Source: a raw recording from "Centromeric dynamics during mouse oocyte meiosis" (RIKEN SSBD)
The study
A collection of confocal time-lapses of mouse oocytes in meiosis, on SUMO, PIAS ligases, Sgo2 and PP2A at centromeres, and on centromeric cohesion.

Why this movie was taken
It is one of several recordings of oocytes expressing a fusion placed at kinetochores, mEGFP-Rec8f-mCherry-CENP-C. By its name, the Rec8 fragment between the two tags is cleavable; companion movies use a non-cleavable version (nc). Left panel: fluorescence, a maximum projection of 5 planes 3.9 µm apart; green is mEGFP and magenta mCherry, probably both on this fusion (the archive's colour key seems copied from another set), so overlap looks white. Right panel: transmitted light, middle plane only. There are 270 frames, about 2.01 min apart, from 0 to 539.8 min; 0.138 µm per pixel, each panel 35 µm wide. The stage at the first frame and any treatment are not recorded. Jumps of the whole field are probably the microscope re-centring. Images are smoothed, gamma 0.8, with one fixed contrast per channel; bleaching is uncorrected, and the few, widely spaced planes may miss some spots. The recording was not chosen for what it shows.

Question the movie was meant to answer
Do the green and magenta signals at kinetochores change over time, together or separately, and how does this relate to the arrangement of the spots?

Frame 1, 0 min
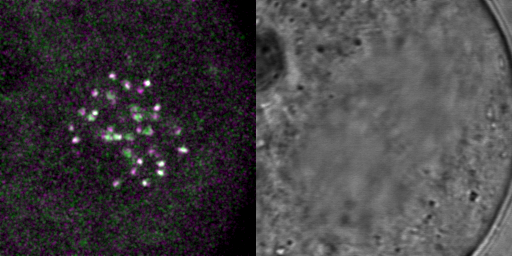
This is a mouse oocyte whose 20 bivalents, each two homologues joined by Rec8 cohesin, will have to be sorted by the meiosis I spindle. In other work, separase is held back by the spindle checkpoint until kinetochores attach, then cleaves Rec8 on chromosome arms at anaphase I, while Sgo2-PP2A keeps pericentromeric Rec8 dephosphorylated and so resistant. The fusion appears to work as a cleavage sensor: CENP-C anchors it at kinetochores, and cutting the Rec8 fragment should free mEGFP while mCherry stays. Selective mEGFP loss would therefore report separase activity there; loss of both would suggest unbinding, bleaching or spots leaving the sampled planes.

Now most kinetochores carry both tags, so the sensor looks largely intact. About 30 spots are resolved, fewer than the 40 expected, probably because some overlap or lie between planes. A few blurrier ones look richer in mEGFP, perhaps from focus or unequal tag maturation, so single-spot ratios need caution. Kinetochores form a loose field about 15 by 12 µm, lying obliquely across the middle of an elongated, granule-poor zone without a nuclear envelope or nucleolus. That zone is probably already a bipolar spindle excluding organelles, so this fits prometaphase I well after nuclear breakdown, with bivalents gathered at the equator but not yet in a tight plate.

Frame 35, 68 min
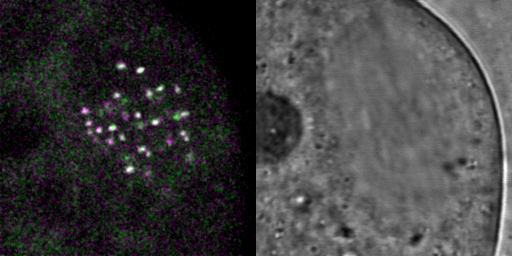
The oocyte is still in meiosis I before anaphase, and its bivalents appear to be orienting on a bipolar spindle. Over the first 25 min or so, the elongated granule-poor zone and the kinetochore field across it turn together until the zone lies roughly parallel to the nearby cortex. Faint lengthwise striations, probably spindle microtubules excluding organelles, show that the spindle axis lies largely in the image plane.

The kinetochores tighten into a belt across the spindle's middle, about 13 µm wide and 10 to 11 µm deep from about 34 to 58 min. At 22 to 44 min spots recur in pairs roughly 4 µm apart along the spindle axis, more often than in other directions, as expected if homologous kinetochores are pulled to opposite poles. The belt then loosens to about 13 µm deep, and by 68 min several kinetochores lie farther poleward, suggesting alignment is incomplete or bivalents still oscillate, although spindle tilt could contribute.

Most kinetochores still carry both mEGFP and mCherry, with a steady ratio and no selective mEGFP loss, so the sensor gives no sign of separase cleavage. Individual mEGFP-rich or mCherry-rich spots come and go.

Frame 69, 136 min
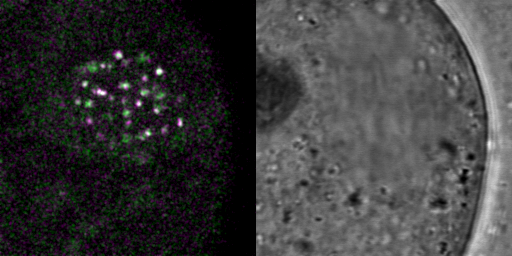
The bivalents remain in a long prometaphase-to-metaphase I, still held together and repositioning on the spindle rather than separating. Kinetochores regroup from frame to frame: the field lengthens along the spindle axis to about 14 to 15 µm at 106 to 118 min, draws in to about 11 µm for most of 120 to 128 min, and is about 12 µm at 136 min. No two sets move steadily toward opposite poles, so this is not anaphase. Through 98 to 128 min spots recur in pairs about 3.4 µm apart along the spindle axis, about twice as often as in other directions, so many homologous kinetochores probably already face opposite poles. In other mouse oocyte work, stable biorientation is reached only after attachments are corrected. Such correction may still contribute to the movements, but spindle rocking could rearrange the projected spots too, and single pairs cannot be followed at this spacing.

Lengthwise striations persist, supporting a bipolar spindle still roughly parallel to the nearby cortex. Its outline is less distinct by 136 min, perhaps through tilt or focus.

Most kinetochores retain mEGFP with mCherry at an unchanged ratio. The slightly dimmer final frame affects both tags, which fits focus, so separase is probably still inactive at this sensor.

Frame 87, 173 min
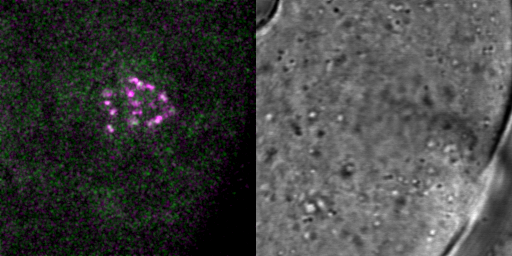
The oocyte has gone through anaphase I: separase has apparently been released, the sensor has been cut and the homologues have parted. Through 155 min kinetochores carry both tags, in pairs about 3 µm apart along the spindle axis, as bioriented homologues would be. At 157 min the mEGFP-to-mCherry ratio has slipped by about a sixth while the kinetochores still form one barely lengthened field. At 159 min it is down by nearly a third and the field has stretched along the spindle, and at 161 min two sets lie about 17 µm apart. The ratio reaches about half its earlier value by 163 to 165 min and stays there. Cleavage thus appears to start at or just before homologue separation and to continue through it, although 2 min sampling and noise leave the exact order open. mCherry is retained, so bleaching or CENP-C unbinding fits poorly, and a companion oocyte with the non-cleavable fusion keeps its ratio through the same division. Cutting of native arm Rec8 is inferred.

Near the larger set, the cortex bulges and folds inward at 161 min, and a deep indentation follows, consistent with polar body extrusion. Only one set is visible afterwards; the other probably left the field or sampled planes. By 173 min the visible kinetochores have gathered within roughly 9 by 6 µm. Sister kinetochores probably remain joined, since no more spots appear than one set of 20 sister pairs would give.

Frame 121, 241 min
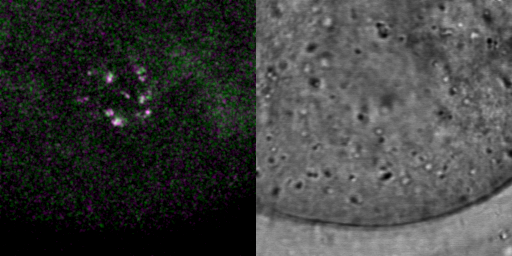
The oocyte is probably moving from meiosis I toward meiosis II, with separase shut off again: kinetochores regain mEGFP and so appear to be loading uncut sensor. The mEGFP-to-mCherry ratio stays at its minimum until about 193 min, climbs through 195 to 207 min, and is close to its pre-anaphase value by about 210 to 240 min, so the recovery takes about an hour after anaphase I. mEGFP at each kinetochore rises by about half while mCherry falls by only about a tenth, which points to newly made or exchanged fusion, since cut molecules cannot regain their tag. Two companion oocytes with the cleavable fusion lose and regain mEGFP on a similar schedule. The recovery does not mean that native Rec8 is restored.

The retained set stays together and rearranges rather than separating into two groups. Its kinetochores form an elongated cluster, then an open ring about 8 to 9 µm across with a sparse centre from about 215 min. This could be chromosomes around an assembling meiosis II spindle; no nuclear envelope is evident. About 12 to 15 spots are resolved throughout, against 20 expected if each is still a pair of sister kinetochores. From about 233 min each spot dims in both channels by about a quarter without a change in ratio, so this is not cleavage.

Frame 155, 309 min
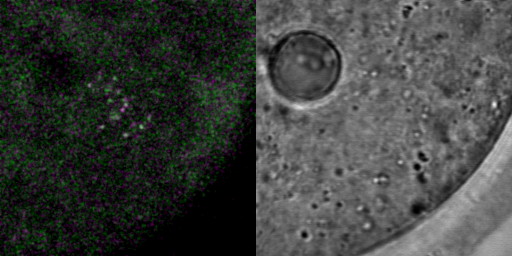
The oocyte is probably in prometaphase II, building and aligning its meiosis II spindle, with no sign that separase has switched on again. Between about 233 and 265 min each kinetochore spot loses roughly half its signal, equally in mEGFP and mCherry, and by 270 to 309 min the new level is steady. Cleavage would remove mEGFP alone, and bleaching would not come as one step after 155 stable minutes. The step fits sister kinetochores coming apart as they lose co-orientation, so that one bright spot becomes two dimmer ones; companion oocytes with the cleavable and the non-cleavable fusion also dim per spot at this stage as their spot number roughly doubles. Here few spots are resolved, often 7 to 16, so depth loss must contribute. In other mouse oocytes, prometaphase II also starts about 80 min after anaphase I, and sister kinetochores separate during it [PMC6680117; PMC8629431].

The kinetochore ring opens into a scatter about 15 µm across by 253 min. From about 273 to 281 min two sparse groups lie some 9 to 10 µm apart, but spots fill the space between them by 287 to 293 min, so this was not anaphase II. By 309 min they form an oblique band about 10 by 5 µm, which could be a forming metaphase II plate seen nearly edge-on.

The sharply outlined sphere, about 10 µm wide, that comes into focus beside the kinetochores is very probably the body that already lay next to the meiosis I spindle. It excludes the fluorescence and contains none of the spots, so it is an inclusion such as an oil droplet or vacuole, not a re-formed nucleus.

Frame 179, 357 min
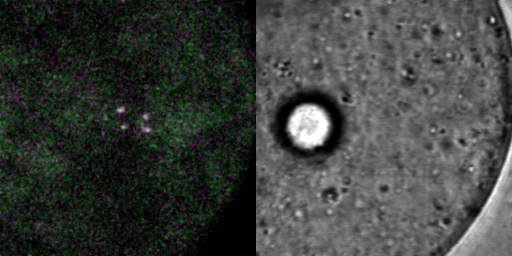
The oocyte appears to be aligning its chromosomes on a meiosis II spindle, before sister separation and with no coordinated cut of the sensor. The kinetochores keep forming a band that shortens, reforms and by 341 to 349 min opens into a field about 11 by 7 µm with more spots resolved. From about 320 min, and most clearly after 341 min, spots tend to recur in pairs 1.6 to 1.8 µm apart across the short side of this band. Sister kinetochores at metaphase II lie about 1.6 µm apart along the spindle axis in other mouse oocytes [PMC6680117], so the pairs are probably bioriented sisters and the band a plate seen nearly edge-on.

A smooth, granule-poor zone comes into view on one side of the band, centred about 6 µm from it along the pair axis. It is probably one half of the meiosis II spindle excluding organelles, with the other half out of the transmitted-light plane. No two sets move steadily apart. In other mouse oocytes, Emi2 restrains APC/C at metaphase II, keeping separase inhibited, but arrest is not established here.

By 357 min only about five kinetochores are evident, yet they remain bright and include spots with both tags. The neighbouring droplet or vacuole has simultaneously gone far out of focus, so most kinetochores have probably left the sampled planes rather than lost CENP-C. The two mCherry-rich spots are too few to indicate separase activity.

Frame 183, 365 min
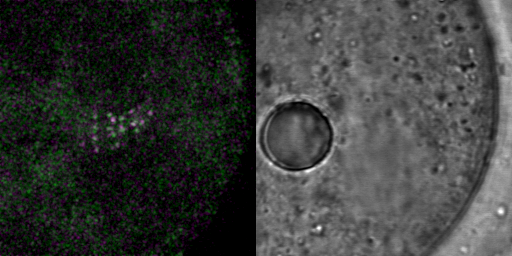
The chromosomes are still together in meiosis II, and their sensor is largely uncut. The drop to about five kinetochores at 357 min was therefore a sampling loss, as suspected. Roughly ten reappear by 359 to 361 min, they look dim at 363 min, and about twenty are resolved at 365 min as the neighbouring droplet or vacuole returns to focus. CENP-C could hardly leave and reload in step with that focus.

At 359 to 361 min the kinetochores look split by a gap of a few micrometres, but the gap does not widen and is filled by 363 to 365 min, so this is not sister separation. They now form a slanting band about 8 by 6 µm beside the granule-poor zone, with many spots paired about 1.7 µm apart across it. This fits a metaphase II plate seen nearly edge-on, with bioriented sister kinetochores facing toward and away from the half-spindle. About twenty spots from 40 sister kinetochores means that half are still missed. Most spots carry both tags in mixed ratios, so there is still no sign of renewed separase activity.

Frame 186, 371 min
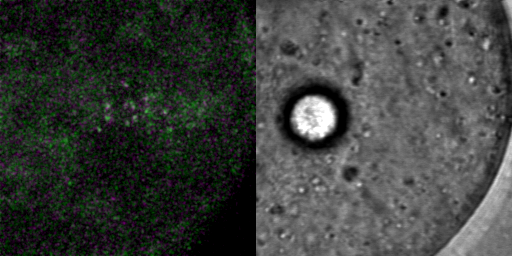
The oocyte still appears to be in meiosis II before sister separation, and nothing here suggests that separase has been reactivated. Its kinetochores stay in one loose group, about 10 by 5 µm at 369 min, against about 8 by 6 µm at 365 min. Spots cluster more tightly at 367 min, then spread again with small gaps that shift between frames, so no two sister sets move apart. Pairing about 1.6 µm apart across the group continues, so a plate of bioriented chromosomes that tilts or is unevenly sampled explains the changes better than lost attachments.

By 371 min the kinetochores dim in both mEGFP and mCherry and fewer are clear, but the droplet or vacuole defocuses strongly and a different set of granules appears at the same time. The sampled depth has therefore probably shifted through the oocyte, which also explains why the granule-poor spindle region is less distinct. The remaining spots carry mixed tag ratios, some still with strong mEGFP, which argues against coordinated sensor cleavage, although the dim signal limits this test.

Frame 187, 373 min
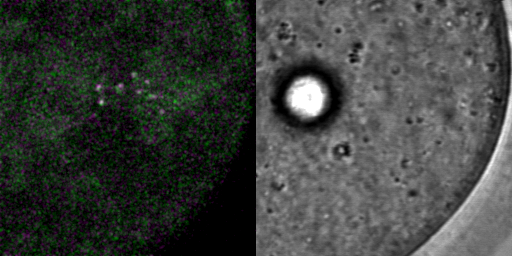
The oocyte still shows no sister separation, and its kinetochores still hold CENP-C-anchored sensor that is largely uncut. About eight or nine kinetochores are now clear, sharper than at 371 min, in a loose arc roughly 9 by 5 µm. Most carry both mEGFP and mCherry. A few lean toward mCherry, but no more than in earlier mixed frames, so the dimming at 371 min was probably a sampling effect rather than loss of the sensor.

The pair at the end of the arc nearest the droplet or vacuole keeps its spacing and shifts together with that body and the cortex. This displacement therefore belongs to the whole oocyte or field, not to chromosomes pulled along the spindle. The droplet is even further out of focus although the spots are crisper, so its focus is only a rough guide to kinetochore sampling. With fewer than a quarter of the 40 sister kinetochores resolved, this frame alone cannot show whether the plate is aligned.

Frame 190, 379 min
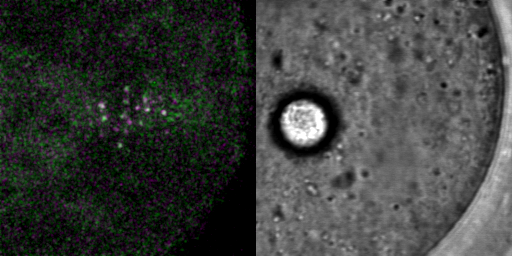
The oocyte still appears to hold its sister chromatids together in meiosis II, with a largely uncut sensor. Only about five dim kinetochores are clear at 375 min, but more than twenty spots appear at 377 min, just as the droplet or vacuole comes into focus, and about fourteen remain at 379 min. Kinetochores could not lose and reload CENP-C this fast, so the sampled depth has shifted again. The mCherry-leaning spots at 375 min are likewise no sign of separase activity, because many spots with strong mEGFP follow.

More than twenty spots cannot come from 20 unresolved sister pairs, so at least some sister kinetochores are now seen separately. The fuller view at 377 min shows them spread over about 11 by 8 µm, beside the smooth granule-poor zone. Pairs about 1.6 µm apart recur across the field and point toward that zone, so it is probably a half-spindle and the field its metaphase II plate, a little tilted. At 379 min the spots still form one loose group, with mixed tag ratios and no two sets moving apart.

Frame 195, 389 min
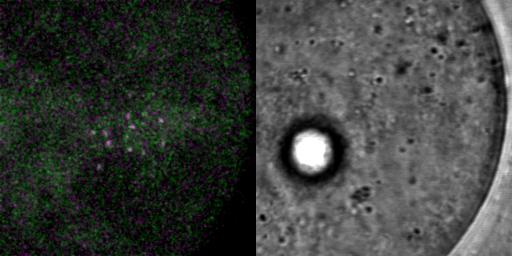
The oocyte still appears to hold its sister chromatids together in meiosis II, with chromosomes on a probable spindle and not separating. At 383 min about twenty kinetochore spots fill a field about 10 by 8 to 10 µm. Gaps open between small clusters, most clearly at 387 min, but the groups do not move steadily apart. Spots still recur in pairs about 1.6 µm apart along the line toward the granule-poor zone, as bioriented sister kinetochores would, so a tilted plate is more likely than general misalignment, though single unaligned chromosomes could be missed.

Through 387 min most kinetochores carry mixed mEGFP and mCherry, including a strongly mEGFP-positive one at 385 min, so the sensor is largely uncut. By 389 min only about ten are clear and several lean toward mCherry. The spindle zone and droplet or vacuole lose definition at the same time, pointing to another depth shift. Separase activity would need this mEGFP loss to persist across many kinetochores; one dim frame cannot show that.

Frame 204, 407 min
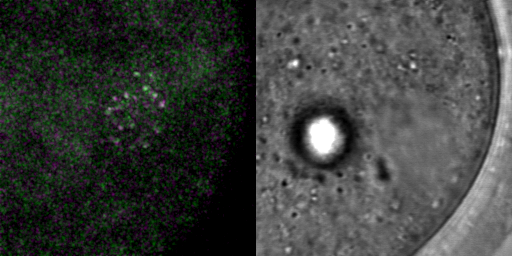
The oocyte still appears to hold its sister chromatids together in meiosis II, and its kinetochores show no coordinated cut of the sensor. The mCherry lean at 389 min did not persist: kinetochores carry mixed tags again at 391 to 393 min, more than twenty are resolved at 395 min as the droplet or vacuole comes into focus, and several at 401 and 407 min are rich in mEGFP. That argues against renewed separase activity and for a sampling effect at 389 min.

The spindle as a whole is turning. The kinetochores form an oblique band about 11 by 5 to 6 µm at 401 min, with pairs about 1.4 µm apart across it, and both the band and the pair axis have swung by about 30° since 380 min. The broad granule-poor zone has swung with them by about 20°, keeping to the same side of the plate along the pair axis, which supports its identity as a half-spindle. By 407 min the band broadens into an open, ring-like scatter about 10 by 8 µm, probably because the plate also tilts. No two sets keep moving apart.

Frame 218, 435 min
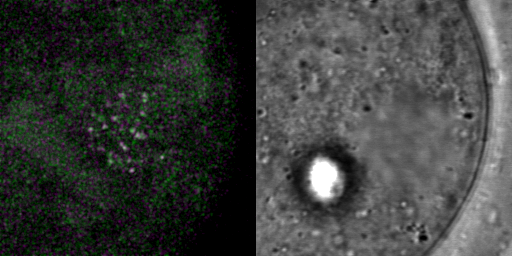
The oocyte still appears to hold its sister chromatids together in meiosis II while its spindle keeps turning. The open scatter of kinetochores seen at 407 min persists for nearly 30 min as a rounded field about 8 to 10 by 10 to 11 µm, with roughly twenty spots resolved. Small internal gaps shift, but no two sets move apart. Pairing across the field is no longer clear, so the metaphase II plate is probably seen more obliquely or nearly face-on. Much of the jump between 425 and 435 min is shared with the droplet or vacuole, so it is mostly whole-field displacement.

The granule-poor zone becomes broader and clearer by 425 to 435 min and continues to swing around the chromosomes, by a further 25° or so, until it points almost straight at the nearest cortex. The kinetochores stay at its inner edge, as expected of a plate carried round with a rotating half-spindle. An Emi2-type arrest would fit the persistent group, but is not tested.

Most kinetochores carry both tags, with some rich in mEGFP at 417 and 431 min. Both signals look dimmer at 435 min, without selective mEGFP loss, so there is no sign of renewed separase activity.

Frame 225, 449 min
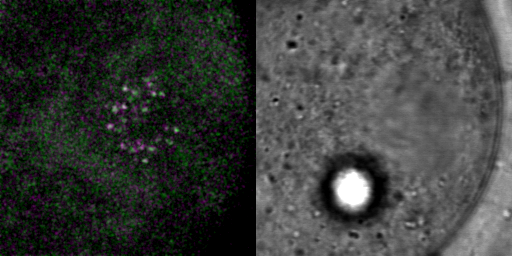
The oocyte still appears to hold its sister chromatids together in meiosis II, with no sign of renewed separase activity. Its kinetochores keep the broad arrangement seen since 407 min: they look more compact at 437 min, narrow to about 7 by 12 µm at 445 min, then reopen by 447 to 449 min into an incomplete ring about 10 by 11 µm with a sparse centre. The gap that now partly divides them is only 2 to 3 µm and separates groups lying side by side along the plate. Anaphase II would instead part sisters along the spindle axis, which, judged from the granule-poor half-spindle, now points roughly at the cortex.

The droplet or vacuole and the chromosomes gradually shift by about 3 µm relative to each other, beyond the shared field jumps. The spindle's slow turning, droplet drift or both could cause this, and a tilting metaphase II plate would explain the narrowing and reopening.

About twenty kinetochores carry mixed tags at 449 min. Several lean toward mCherry, but others keep clear mEGFP, so the sensor remains largely uncut.

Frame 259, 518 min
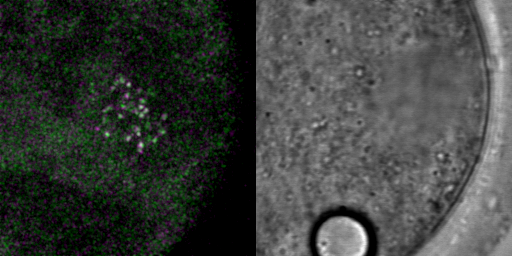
The oocyte still holds its kinetochores in one group in meiosis II, consistent with a metaphase II arrest, while its spindle goes on turning. Roughly twenty spots form a field steady at about 10 by 7 to 8 µm. From about 460 min pairs 1.4 to 1.6 µm apart are again clear across it, most strongly at 492 to 522 min, as bioriented sister kinetochores in a plate seen nearly edge-on would be. A gap partly divides the field at 484 to 496 min, but it runs between groups along the plate, not between sisters, and the field is continuous again by 518 min, so this was not anaphase II.

The granule-poor half-spindle swings by about 50° in this interval, past the direction of the nearest cortex and on to its other side, and the pair axis turns with it. The direction of the cortex hardly changes, so the spindle rotates relative to it. In other mouse oocytes the metaphase II spindle is kept parallel to the cortex [PMC8448345]; what drives the turning here is not shown. The droplet or vacuole moves from about 12 to 19 µm away and changes direction less than the spindle, so it drifts independently at least in part.

Some kinetochores are mEGFP-rich at 484 min and several lean toward mCherry at 506 min, but most carry both tags at 518 min. The sensor therefore remains largely uncut, with no sign of renewed separase activity.

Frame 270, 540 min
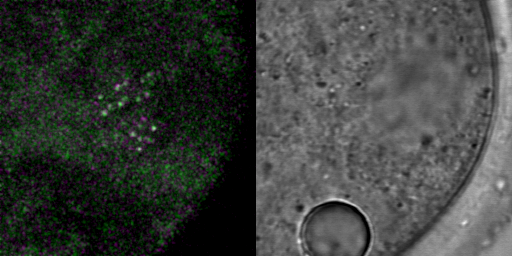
The oocyte ends the recording with its sister chromatids apparently still together in meiosis II, consistent with a metaphase II arrest. Its kinetochores change arrangement without lengthening: they form a partial ring at 530 min, a more continuous field at 536 min, and by 540 min two groups within about 10 to 11 by 7 to 8 µm. The 2 to 3 µm gap resembles earlier ones that closed, and again separates groups along the plate. The sister pairs, about 1.6 µm apart, lie across the plate toward the granule-poor half-spindle, and their spacing has not grown. The end of the movie prevents following the gap, but without movement along the spindle axis or mEGFP loss it is not evidence of anaphase II. The spindle has almost stopped turning in these last 30 min, with kinetochores still at the inner edge of the granule-poor zone.

Several kinetochores lean toward mCherry at 522 and 530 min, but mixed or mEGFP-rich spots return each time, including at 540 min. The two tags thus parted in a coordinated, lasting way only at anaphase I, alongside homologue separation; mEGFP then recovered, and later shifts fit focus and noise better than renewed separase activity.

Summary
Rec8 cohesin holds meiotic chromosomes together until separase cleaves it. This oocyte reports separase activity at kinetochores: CENP-C anchors the fusion there, and cutting the Rec8 fragment should release mEGFP while mCherry stays.

At 0 min the kinetochores, most carrying both tags, lay loosely across what was probably already a bipolar meiosis I spindle. They formed a belt at about 34 to 58 min, loosened it, and kept rearranging until 155 min, with homologous kinetochores tending to pair 3 to 4 µm apart along the spindle. mEGFP began to fall at 157 min, the kinetochore field stretched at 159 min, and at 161 min two sets lay about 17 µm apart. The cortex indented, as in polar body extrusion, and one set stayed in view.

From about 195 to 219 min the kinetochores regained mEGFP, so separase had probably been shut off again. Between about 233 and 265 min each spot lost about half of both tags, as expected if sister kinetochores came apart in prometaphase II, with some depth loss. Later, spots paired about 1.6 µm apart across a band, fitting bioriented sisters in a metaphase II plate. From about 350 to 530 min this plate and an adjoining granule-poor half-spindle turned together by roughly 125°. No anaphase II followed by 540 min.

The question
Yes: the tags change both together and separately, and the difference is informative. They stay at a constant ratio through 155 min despite large rearrangements. They part at anaphase I: the mEGFP-to-mCherry ratio slips at 157 min, when the kinetochores still form one field, and halves by 163 to 165 min, after the two sets have separated. Cleavage therefore starts at or just before homologue separation, within the limits of 2 min sampling. A companion oocyte with the non-cleavable fusion keeps its ratio through anaphase I, and two more with the cleavable fusion lose and regain mEGFP similarly, so cleavage is the likely cause.

The ratio recovers by about 210 to 240 min. The later drop, as the ring opens and spreads, affects both tags equally and so is not cleavage. In meiosis II the ratio stays near its starting value to 540 min; brief leans toward mCherry do not persist. Depth shifts and wide plane spacing limit single-spot ratios.

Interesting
1. The sensor is cut within minutes of anaphase onset, although native Rec8 between sister kinetochores often persists through anaphase I in mouse oocytes and goes only after telophase, while pericentromeric Rec8 remains [PMC8629431]. Sgo2-PP2A may not cover a CENP-C-anchored fragment. Confidence is high for the selective mEGFP loss, low for the reason. Compare sensors at kinetochores and pericentromeres, with PP2A recruited or Sgo2 depleted.

2. mEGFP returns within about an hour of anaphase I while mCherry falls only slightly. Kinetochores may exchange CENP-C for uncut or newly made fusion, whose mCherry may mature later. Confidence is moderate. Bleach or photoconvert the fusion after anaphase, with and without blocking translation.

3. The meiosis II spindle appears to turn relative to the nearby cortex, swinging past perpendicular to it, whereas it is normally kept parallel [PMC8448345]. The droplet moves less, so this is not simply the whole oocyte rolling. Confidence is moderate for the turning, low for its cause: imaging stress, the inclusion, or weak cortical anchoring. Label tubulin, DNA and actin, and image finer planes in uninjected oocytes.

